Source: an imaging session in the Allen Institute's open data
# Cells that are busiest when the mouse runs and the screen is blank

Scattered through the upper visual cortex of this mouse are a few dozen neurons that look wrong. Their neighbours appear as thin rings, with calcium indicator in the cytoplasm and a dark nucleus. These cells glow solid. Such filling is usually taken as a sign of poor health, and the standard advice would be to ignore them.

Yet most carry an orderly signal, opposite in sign to that of their typical neighbour. They are most active when the animal runs in front of a blank screen. Almost any grating shuts them down, and so can a small patch placed where it excites the cells around them. Whether they are a distinct cell type or ordinary neurons changed by the indicator remains open. Either way, they reveal a fast, local and nearly indiscriminate suppression.

## The circuit and the experiment

Layer 2/3 of visual cortex combines visual drive from layer 4 and the thalamus with input from other cortical areas and with signals about the animal's state. Its excitatory neurons fire sparsely, held down by local inhibition. The Cux2 line used here puts the indicator GCaMP6f mainly into excitatory neurons of layers 2/3 and 4.

One female mouse, four and a half months old, watched a screen for 68 minutes with no task or reward. She ran for 72% of that time, typically at 27 cm/s. Ten minutes of small grating patches at 81 positions were followed by 1,500 large drifting gratings. These combined four orientations, five spatial frequencies and five temporal frequencies, and each lasted one second, with 1.25 seconds of grey between them. Judging by the neural responses, the logged stimulus times were one second late throughout, and all timings here allow for that.

Four sites, here called A to D, were each imaged at nominal depths of 150 and 250 µm. All four are labelled primary visual cortex, which the recording cannot confirm. They yielded 497 distinct cells. The upper planes held 368, of which 317 were rings and 42 were filled, meaning at least 15% brighter at the centre than at the rim. Only site C had a well-populated lower plane, with 106 cells, called the deep plane below. "Activity" means firing inferred from calcium; no spikes were recorded.

## Gratings switch the filled cells off

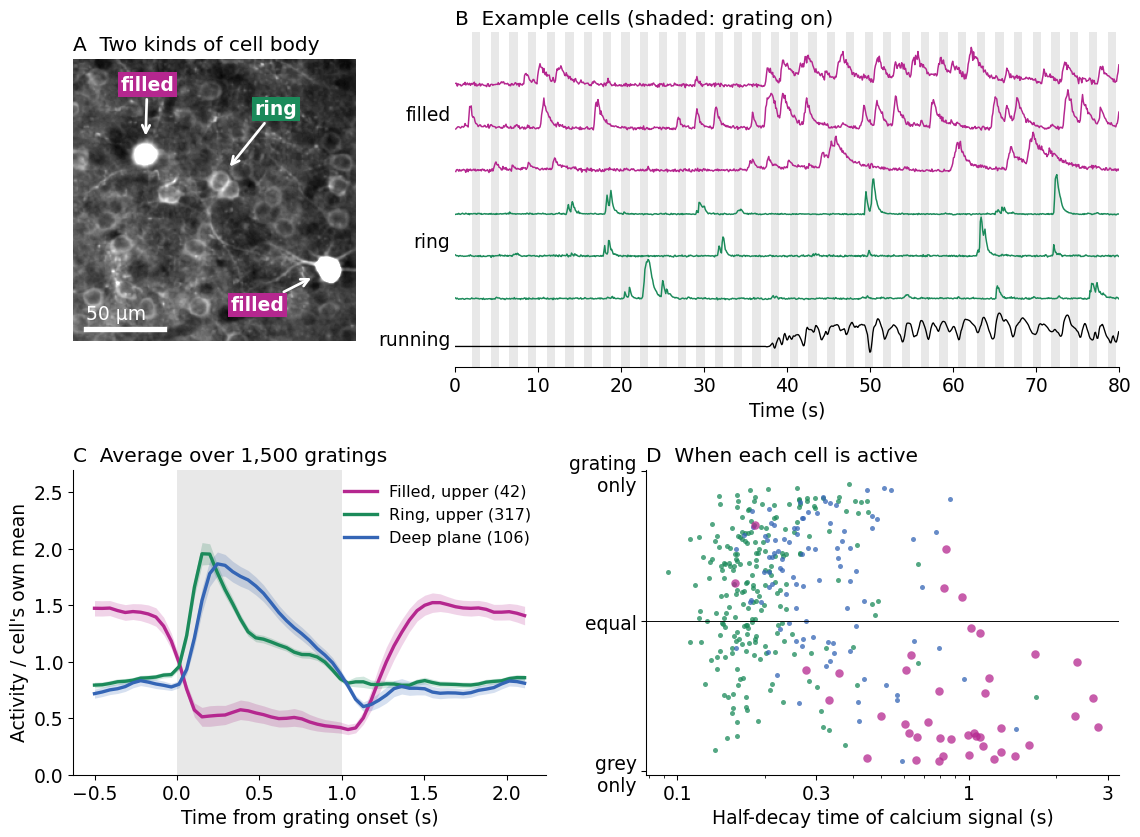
The two groups were defined by appearance, but they differed in much else. Filled cells looked larger, 16.5 µm across against 13 µm, and gave far stronger signals. Their calcium signals took a median 0.91 seconds to fall by half, against 0.18 seconds in ring cells.

Gratings suppressed 30 of the 42 filled cells (71%) and excited three. Among ring cells the balance was reversed, with 12% suppressed and 51% excited. Suppressed cells were the majority of filled cells at every one of the four sites. The median filled cell lost 81% of its grey-screen activity while a grating was on.

The switch was fast. In the suppressed cells, fluorescence turned downward within about a tenth of a second of grating onset, as early as the ring cells began to respond. (The plotted activity seems to fall even earlier because inferring it blurs time.) Average activity stayed low for the full second, was halfway back a quarter of a second after the grating ended, and then held a plateau. Four cells overshot with a burst, but most behaved as though a brake had been lifted from a steady drive.

The duller explanations do not fit. The suppression was present in the raw fluorescence of 29 of the 30 cells, and it was roughly ten times the dip in the surrounding tissue. It appeared in both halves of the session. It persisted when running speed was steady and when the mouse stood still. Nor is it a slow indicator making late excitation look like suppression: when ring-cell signals were artificially slowed to match, only 3% appeared suppressed.

Filling was neither necessary nor sufficient, however. The 38 suppressed ring cells outnumbered the suppressed filled ones and had normal, fast signals. In the deep plane, only 3 of 18 filled cells were suppressed and 11 were excited. The link between appearance and function belongs mainly to the upper planes.

One likely mechanism is inhibition recruited by the grating, acting on cells whose own visual excitation is too weak to overcome it. Withdrawal of an excitatory input would look the same in calcium. Such "suppressed-by-contrast" responses are known in the retina and thalamus as well as the cortex (Frontiers in Cellular Neuroscience, 2018, PMC6119723), so they could be inherited.

## Their receptive fields can be negatives of their neighbours'

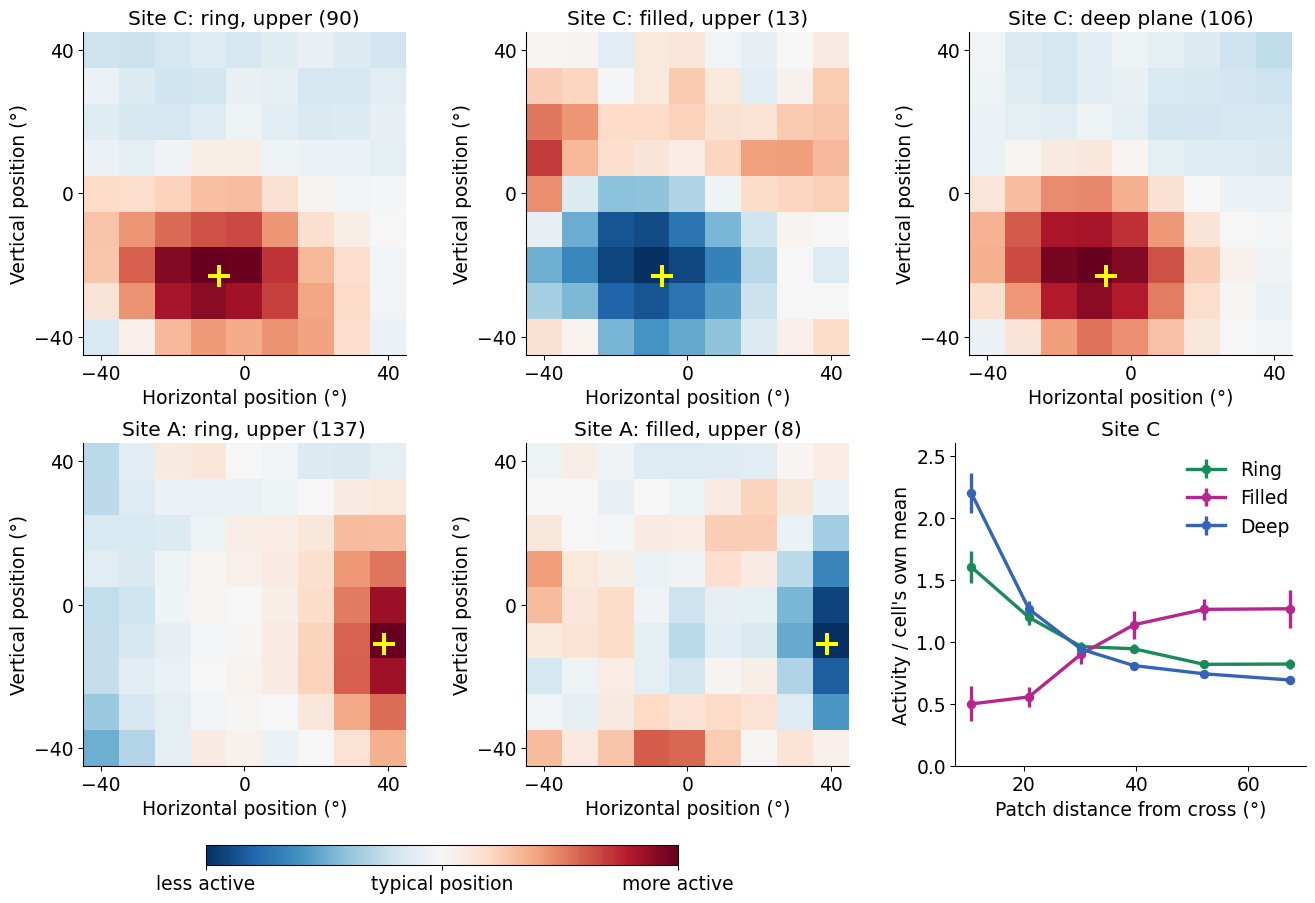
If gratings merely distracted or startled the mouse, the position of a small patch should matter little. It mattered a great deal. Activity depended on patch position in 29 of the 42 filled cells, against 85 of the 317 ring cells.

At site C, ring cells were driven best by patches about 23° below the centre of the mapped area. Patches within 15° of that spot reduced the median filled cell to 21% of its activity during distant patches. Eight of the 13 filled cells there were individually suppressed. The suppression faded over roughly 30° to 40°, much the same distance over which the ring cells' excitation faded. The smoothed average maps of the two groups were close to negatives of each other, with a correlation of −0.88.

Site A looked at a region some 45° away, at the edge of the mapped area, and the trough of its filled cells moved there too. Five of its eight filled cells were suppressed at the ring cells' best spot, and the maps correlated at −0.72.

The other two sites were less tidy. At site B the maps barely matched (−0.13), though most filled cells there lay in a different part of the imaged field from the ring cells. At site D the ring cells had no clear common map. The ring cells that large gratings suppressed did not show a consistent inverted map either.

At two sites, then, the suppression is tied to the piece of the visual world that the local cortex represents. Nearby interneurons could do this, as could the loss of an input from that part of the scene. Distant patches left the median filled cell at these sites about as active as on grey, so the troughs appear to be true suppression.

## Running turns up the drive

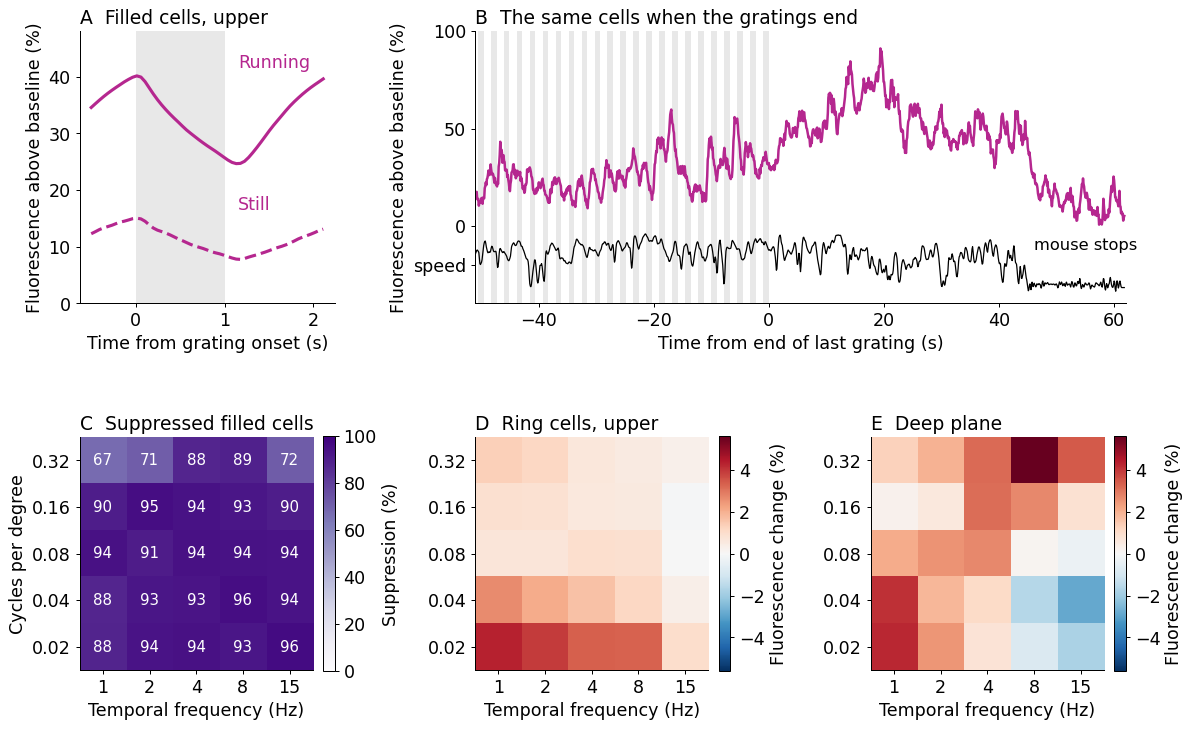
Running acted differently on the two groups. On a grey screen it tripled the activity of the median filled cell, while the median ring cell rose only 1.1-fold. In the second half of the session, when rests were more common, the factors were 2.3 and 1.1. The suppressed ring cells fell in between, nearly doubling. Other ring cells showed the effect of running mainly when they had something to respond to. Their responses to preferred gratings were about three times larger, in line with the well-known boost from locomotion (Niell and Stryker, 2010).

For filled cells, moving at all mattered more than moving fast. Their fluorescence averaged 12% above baseline at rest, 29% at speeds below 10 cm/s, and 35% above 30 cm/s.

The end of the session provided a natural test. The gratings stopped, and the mouse kept running, a little more slowly, for about 45 seconds. The filled cells' fluorescence doubled, from 28% to 55% above baseline, higher than in any equally long stretch of the 56 minutes of large gratings, though similar to running during the small patches. When she stopped, it fell to 12%. This happened only once, but it suggests that their activity in grey is sustained and does not need a grating to have just disappeared.

A state signal, perhaps acetylcholine or input from motor areas, may depolarise these cells until they fire without any pattern on the screen. In most ring cells the same signal may stay below threshold until a suitable stimulus arrives. Without a pupil measurement, running cannot be separated from the arousal that accompanies it.

## Suppression is broad where excitation is narrow

The lower row of the same figure compares what silences the filled cells with what drives the others. Among the 30 suppressed filled cells, the median loss of activity was 88% to 96% for every combination of 0.02 to 0.16 cycles per degree with 1 to 15 Hz. Those gratings span drift speeds from about 6 to 750 degrees per second. Only the finest stripes, at 0.32 cycles per degree, let the cells partly escape, with losses of 67% to 89%. A few filled cells were actually excited by those fine stripes.

Ring cells were far choosier. Responses differed between gratings in 188 of the 317. Among the 128 with the most repeatable tuning, the typical cell exceeded half its best response for only three or four of the 100 gratings. Their taste ran to coarse, slow patterns: 68% preferred 0.02 or 0.04 cycles per degree, and 44% preferred 1 Hz. The average ring-cell response was five times larger at 0.02 than at 0.08 cycles per degree, a bias that came mostly from sites A and B.

The brake therefore does not follow the average output of the neighbouring cells. A grating of 0.08 cycles per degree at 15 Hz produced no net response in the ring population, yet it removed 94% of the suppressed filled cells' activity. If interneurons are responsible, they may pool broadly tuned input from deeper layers or the thalamus. Alternatively, even modest inhibition may be enough to silence a cell that sits just above threshold.

## Deeper cells respond more dependably, and neighbours share little

The deep plane at site C looked at the same part of the screen as the cells roughly 100 µm above it, but it responded more dependably. Grating identity mattered to 89% of its cells against 55% above, and patch position to 65% against 27%. The deep cells had much cleaner signals, however. Among cells with good signals that were not filled, the gap in grating tuning narrowed to about 95% against 75%.

Preferences differed within this column. Among repeatably tuned cells that were not suppressed, 22 of 71 deep cells preferred 8 or 15 Hz, against 2 of 33 above. The deep plane favoured these high rates mainly for fine stripes, and the median preferred drift speed was about 50 degrees per second in both planes. Upper cells at the other three sites preferred high rates almost as often as deep cells did (25 of 98). The difference may therefore reflect this patch of cortex more than a general rule of depth.

Sideways distance mattered little for tuning. Leaving the filled cells aside, tuned neurons within 50 µm of each other were only slightly more alike in their preferences than those over 200 µm apart, with correlations of 0.07 and 0.05. Their shared trial-to-trial fluctuations were also small and fell with distance, from 0.025 to 0.010. Some of that may be shared background light.

The suppressed filled cells did not fire as one either. During running on grey, with speed accounted for, their fluctuations correlated at 0.04 within a plane and 0.002 between sites. Running and gratings seem to set how likely each cell is to become active, while the timing of each burst is largely its own. That argues against brain movement or a widespread abnormal discharge as the source of their signals.

## Each grating leaves a small, brief trace

Among 185 tuned, excited cells that were not filled, the response to a preferred grating was 5% to 9% smaller, depending on the measure, when the previous grating had the same orientation. The effect is tentative: it was clear only in the first half of the session, and chance arrangements of the trials gave differences of up to about 6%. It was gone for the grating two steps back, and repeating the spatial or temporal frequency had no detectable effect.

Simple fatigue of the responding cell is an unlikely cause, because a cell responded no less when the previous grating had been another of its favourites. Adaptation in orientation-tuned inputs is a better guess.

The filled cells also kept a trace. In 17 of the 30 suppressed cells, activity in the grey interval depended on the spatial and temporal frequency just shown, though this typically explained only 3% of its variation. Gratings that suppressed a cell more deeply were not followed by more activity, which again argues against a simple rebound. Across all cells, the orientation just shown could be read from the grey interval on 39% of trials, where chance is 25%, though lingering calcium may account for some of this. During the next grating that readout was back at chance.

## Ten cells tell the situation, hundreds tell the picture

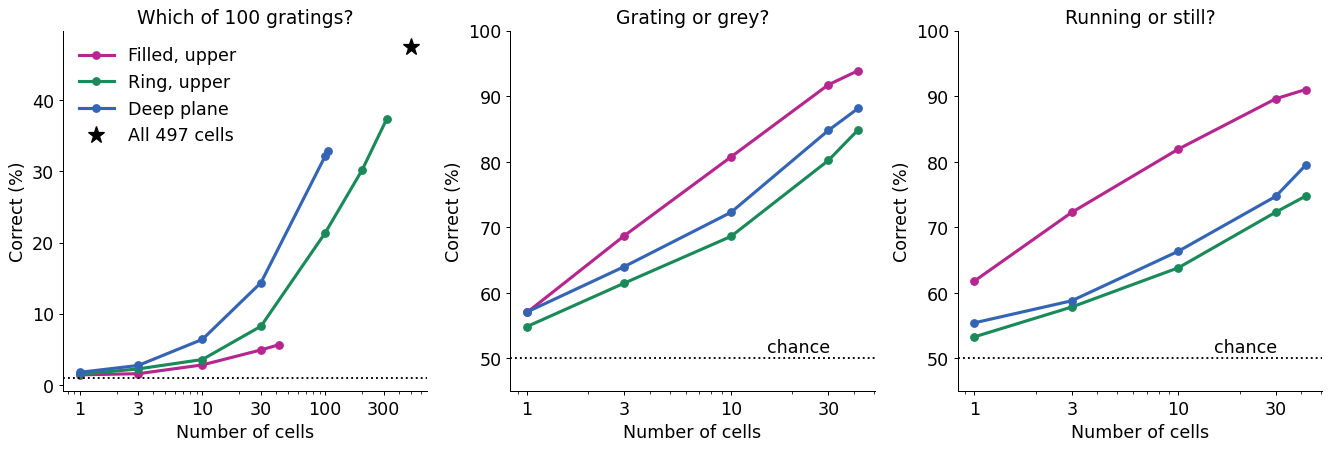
Naming from fluorescence which of the 100 gratings had appeared, on trials the readout had not seen, took many neurons. Thirty ring cells were right 8% of the time, 100 reached 21%, and all 317 reached 37%, against a chance level of 1%. All 497 cells together reached 47%, with no clear ceiling, and gave the orientation alone on 85% of trials. Thirty filled cells managed only 5%. Thirty deep cells reached 14%, but thirty ring cells with strong signals reached about 20%, so the deep plane's lead may reflect signal quality.

State mattered greatly. The full population named the grating on 57% of running trials and 22% of still trials. With equal numbers of trials from each state, orientation was read correctly 82% of the time during running and 68% at rest.

For coarser questions the filled cells led. Ten of them told grating from grey with 81% accuracy, against 69% for ten ring cells. They told running from rest with 82% accuracy, against 64%. About half of that advantage may come from being bright and slow: ten ring cells with strong signals reached 75% for gratings and, when artificially slowed, 71% for running. The rest plausibly follows from a simple rule: a cell that responds alike to nearly all gratings is poor at telling them apart and good at reporting whether one is there.

## What might the filled cells be?

This session shows what these cells do, but not what they are. Other work suggests three possibilities.

They could be inhibitory neurons labelled by accident. VIP interneurons are active during running and suppressed by high-contrast gratings, whereas such suppression was rare in Cux2 cells in an earlier survey (Millman and colleagues, 2020, PMC7591255). The functional resemblance is close, and several filled cells have dendrites radiating in all directions. Against this, the genetic strategy should favour excitatory neurons, and no marker was measured.

They could be excitatory neurons that report missing visual motion. Some layer 2/3 neurons are hyperpolarised by visual flow, and motor and visual inputs can act on them in opposite directions (Jordan and Keller, 2020). A circuit model produces flow-hyperpolarised cells through recurrent inhibition (PLoS Computational Biology, 2024, PMC10950248). A neuron excited by running and inhibited by local motion would signal that expected flow is absent. But the filled cells were only weakly graded by running speed and nearly indifferent to grating speed, so they would make poor comparators of the two. The screen was also never coupled to the wheel, so no prediction was tested.

Finally, they could be neurons altered by too much indicator. GCaMP in the nucleus is known to accompany abnormal calcium signals and impaired responses (eLife, 2022, PMC9699699), and the slow decay seen here is consistent with that.

My guess combines the last two. Heavy indicator loading may have made some superficial neurons unusually active, or built up in those that already were. Their high background activity would then expose an inhibition that many quiet neighbours also receive. Activity level alone does not explain the pattern, because among moderately active upper cells 11 of 14 filled cells were suppressed, against 5 of 30 ring cells. Staining these cells for inhibitory markers, and recording the membrane potential of the ring cells beside them, would separate the possibilities.

